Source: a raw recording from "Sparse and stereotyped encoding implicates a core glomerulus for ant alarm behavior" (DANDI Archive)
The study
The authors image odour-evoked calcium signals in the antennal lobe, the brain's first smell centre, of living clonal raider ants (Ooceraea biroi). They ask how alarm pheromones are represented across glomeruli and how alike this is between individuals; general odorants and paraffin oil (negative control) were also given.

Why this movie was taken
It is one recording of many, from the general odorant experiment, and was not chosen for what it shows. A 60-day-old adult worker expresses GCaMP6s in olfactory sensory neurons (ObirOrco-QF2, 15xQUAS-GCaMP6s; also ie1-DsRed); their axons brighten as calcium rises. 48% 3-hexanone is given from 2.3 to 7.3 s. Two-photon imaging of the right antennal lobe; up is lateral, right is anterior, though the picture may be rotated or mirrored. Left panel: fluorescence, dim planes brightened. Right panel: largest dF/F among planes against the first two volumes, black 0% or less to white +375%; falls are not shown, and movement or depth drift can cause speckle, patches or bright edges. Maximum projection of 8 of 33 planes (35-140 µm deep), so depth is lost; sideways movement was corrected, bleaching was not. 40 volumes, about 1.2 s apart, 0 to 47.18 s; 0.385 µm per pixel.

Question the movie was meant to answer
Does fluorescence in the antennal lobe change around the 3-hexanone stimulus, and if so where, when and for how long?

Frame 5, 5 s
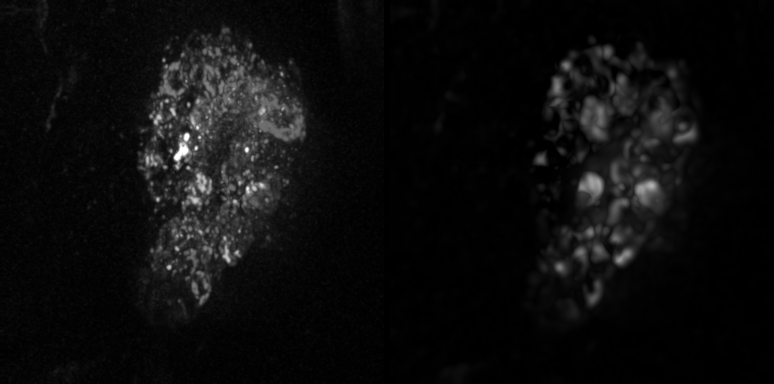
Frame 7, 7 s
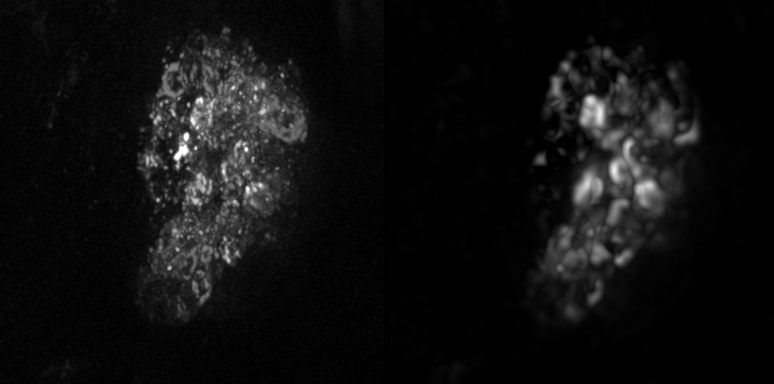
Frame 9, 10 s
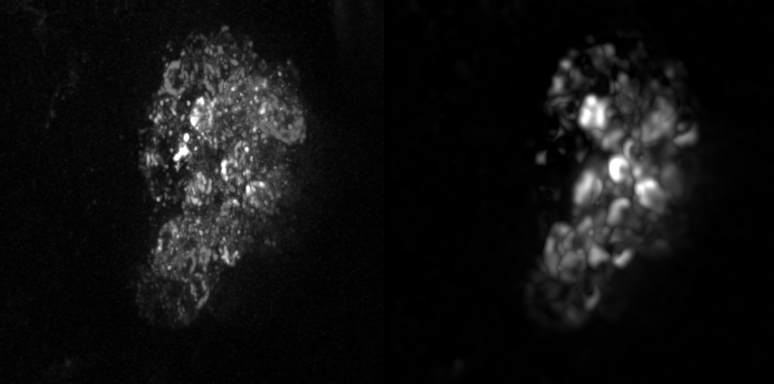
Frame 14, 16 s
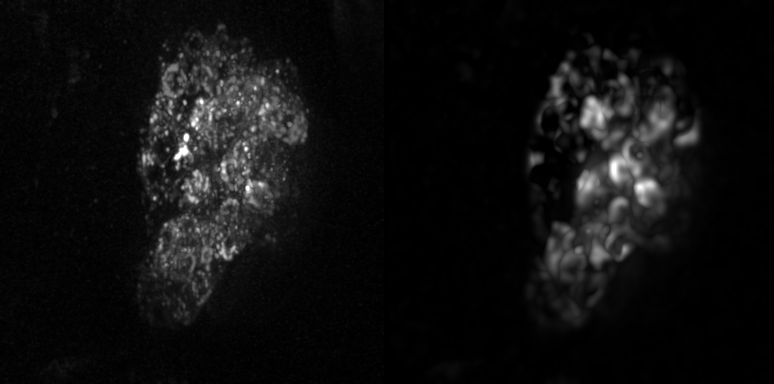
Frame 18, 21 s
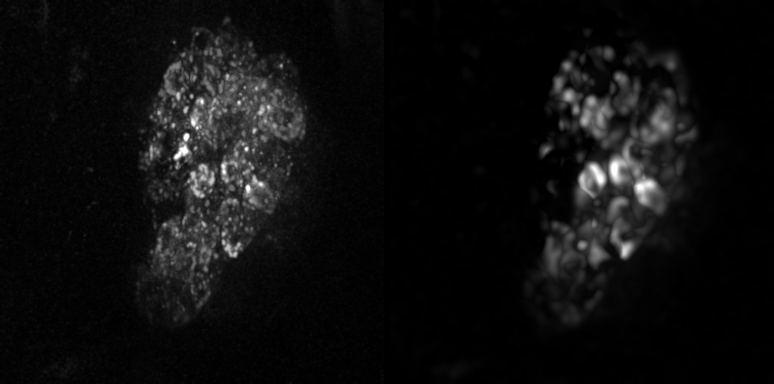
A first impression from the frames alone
One glomerulus keeps raised terminal calcium for about 40 s after the valve closes, in two roughly depth-matched comparisons. Seen: this glomerulus was weak and patchy at 4 s, filled in by 5 s and is still among the brightest structures at 47 s. The lobe's anatomy at 44-47 s resembles that at 4 s: the posterior mid-lobe glomerulus, medial spots and anterior-edge crescent look alike. At 42 and 45 s the anatomy is instead close to the 0 s baseline. The glomerulus stays raised at both positions, while the lateral and medial signals have nearly returned to their 2-4 s level. Established: GCaMP6s alone usually decays within seconds. Inference: its sensory neurons may fire long after offset, or bind ketone so tightly that residual vapour drives them. A persistent glomerulus could carry a memory of recent exposure. Depth error remains the main rival.

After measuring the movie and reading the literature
One ant smell-centre spot stays lit long afterwards
After a 5-second puff of a strong ketone smell, one spot in an ant's first smell centre was still brighter about 40 seconds later, in two recordings of the same ant, while several neighbouring spots had faded more; tissue movement makes the size uncertain, and the cause was not tested.

The cause is untested, and the boldest claim left is narrow: in one ant, anterior mid-lobe glomerulus A was still raised about 40 s after a 5 s puff of 48% 3-hexanone in 2 of 2 trials, and in 0 of 1 ethanol trial. It could not be identified in the other ants. Three-dimensional registration, paraffin oil, lower doses, vapour and spike recordings were not available.

The main movie alone is ambiguous. A keeps 0.83 of its early right-panel signal, against 0.16-0.60 for six other spots. Its neighbour B (0.60) collapses when the tissue returns toward its first depth and is -6% after matching: an internal example of the artefact. A stays raised in both states, but its size depends on the baseline: +92 to +199% against frames 1-2, +57-61% against frame 3, +26-29% against frame 4, and two late frames are +2% and -7% against frame 4, which they match poorly. Frame 4 may already hold early response.

The second trial carries the weight. Sideways position is stable. At a position set by registration alone, A is above even its brightest early volume in 7 of 7 late frames, median +72% at best match; ethanol at the same place gives 0 of 7. At the locally brightest position it is 6 of 7. Ethanol hardly drives A and that movie drifted less, so it limits false positives without testing decay.

'One glomerulus' is too strong. D (+100%) and C (+37%) are also raised late in the main movie, and C (+47%) and M (+30%) in the second. A is the slow end of a range. Slow decay is general: two other ants keep 0.21 and 0.43 of their lobe-mean peak.

The display could have produced part of this. A maximum over 8 planes 15 um apart, with dF/F taken from two early volumes, turns depth shifts into false rises, as in B; so a depth origin for most of the signal keeps 20%. Averaging over time was not used, and fading dye would act the other way.

By inference, lingering vapour on a sensitive receptor is first (45%), then slow calcium handling (20%) and slow receptor termination or firing (15%). Nothing tests memory. The nearest opened paper, PMC4735300, already shows minutes-long, receptor-specific firing after a short pulse in flies and proposes a memory trace; PMC5960692 shows prolonged fly axon calcium. What is new is only the ant, the odour and one unnamed glomerulus. The source paper itself could not be read; its follow-up has no persistence statement that I found.

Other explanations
1. Depth drift (20%). For: B and G flip with depth; A, B and G all rise at frame 3, before clear odour response elsewhere; A's main rise shrinks to +26-29% or about zero against frame 4; A swings with depth in the second trial. Against: raised in both depth states of main; second trial 7 of 7 late frames up at the registered position, ethanol 0 of 7. The ethanol movie drifted less, so it is a weak drift control.
2. Lingering vapour and a sensitive receptor (45%). For: 48% dose; slow decay is common here: late/peak lobe mean 0.21 and 0.43 in the other two 3-hexanone ants. Against: no vapour trace; the carrier air flows constantly. A's apparently early rise is not usable support, because depth shift explains the same in B and G.
3. Slow receptor termination or firing (15%). For: known in flies; decay differs between glomeruli in one trial. Against: different sensitivity gives the same.
4. Slow calcium handling or GCaMP6s saturation (20%). For: plateau to about frame 29. Against: A's matched rise is smaller than C's and D's, which decay faster.
5. Memory of exposure: untested, no behaviour or second odour.

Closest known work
Nearest: PMC4735300 (opened). Fly Or42b neurons fire for minutes after a 0.5 s pulse of methyl 2-propenoate; receptor-specific, argued against residual odour, proposed as a short-term memory trace. Same: channel-specific signal outlasting a pulse, and the memory idea. Different: fly, spikes, known receptor. Left as new: only the ant, this odour, one unidentified glomerulus, axonal calcium for about 40 s.
PMC5960692 (opened): fly sensory axons often show a 'prolonged' calcium class; most glomeruli reach baseline within 20 s of recording; after-patterns did not identify the odour.
PMC4994068 (opened): high doses prolong fly sensory firing; lingering odour v cell cascades left open.
PMC11265976 (opened): same ants, method and odour; no persistence statement found.
PMC9941220 (opened): this ant's alarm pheromone is mainly another ketone, 4-methyl-3-heptanone.
PMC3499765 (opened for search words, no match). PMC6581506 (abstract only): fly terminal calcium sustained on long timescales.

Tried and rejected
Corrected from my first version: frame labels of the right-panel trace; the range against frames 1-2 (+92 to +199%); m2's 0.46 retention had been left out; 'A alone stands out' in the second trial was wrong (A is the largest late blob, +120%, but others reach +103 and +78%); A's early rise is withdrawn as support.
Right-panel values at face value: rejected, since B is about zero after matching. A as the only persistent spot: rejected (D, C). Peak-retention after matching in main (A 58%, D 19%, C 10%) is weak, since peak frames match early ones only at r 0.68-0.74.
Selection bias: A was chosen because it was bright late in main, and in the second trial I first centred on a late maximum. Rerun with registration only and with a peak-based choice: median +72% and +89%; ethanol -18% and -6%, and a free late-maximum search in ethanol still gives only +7%.
Right-panel retention of A (0.63, 0.53) exceeds the 90th (0.44, 0.39) but not the 99th percentile of its lobe (0.68, 0.62). Ethylpyrazine in another ant keeps 0.70 of a small lobe mean.
Folders: other2 = rec_15990846, other3 = rec_15999063, other4 = rec_15998601, other5 = rec_15991539, other6 = rec_15998535.

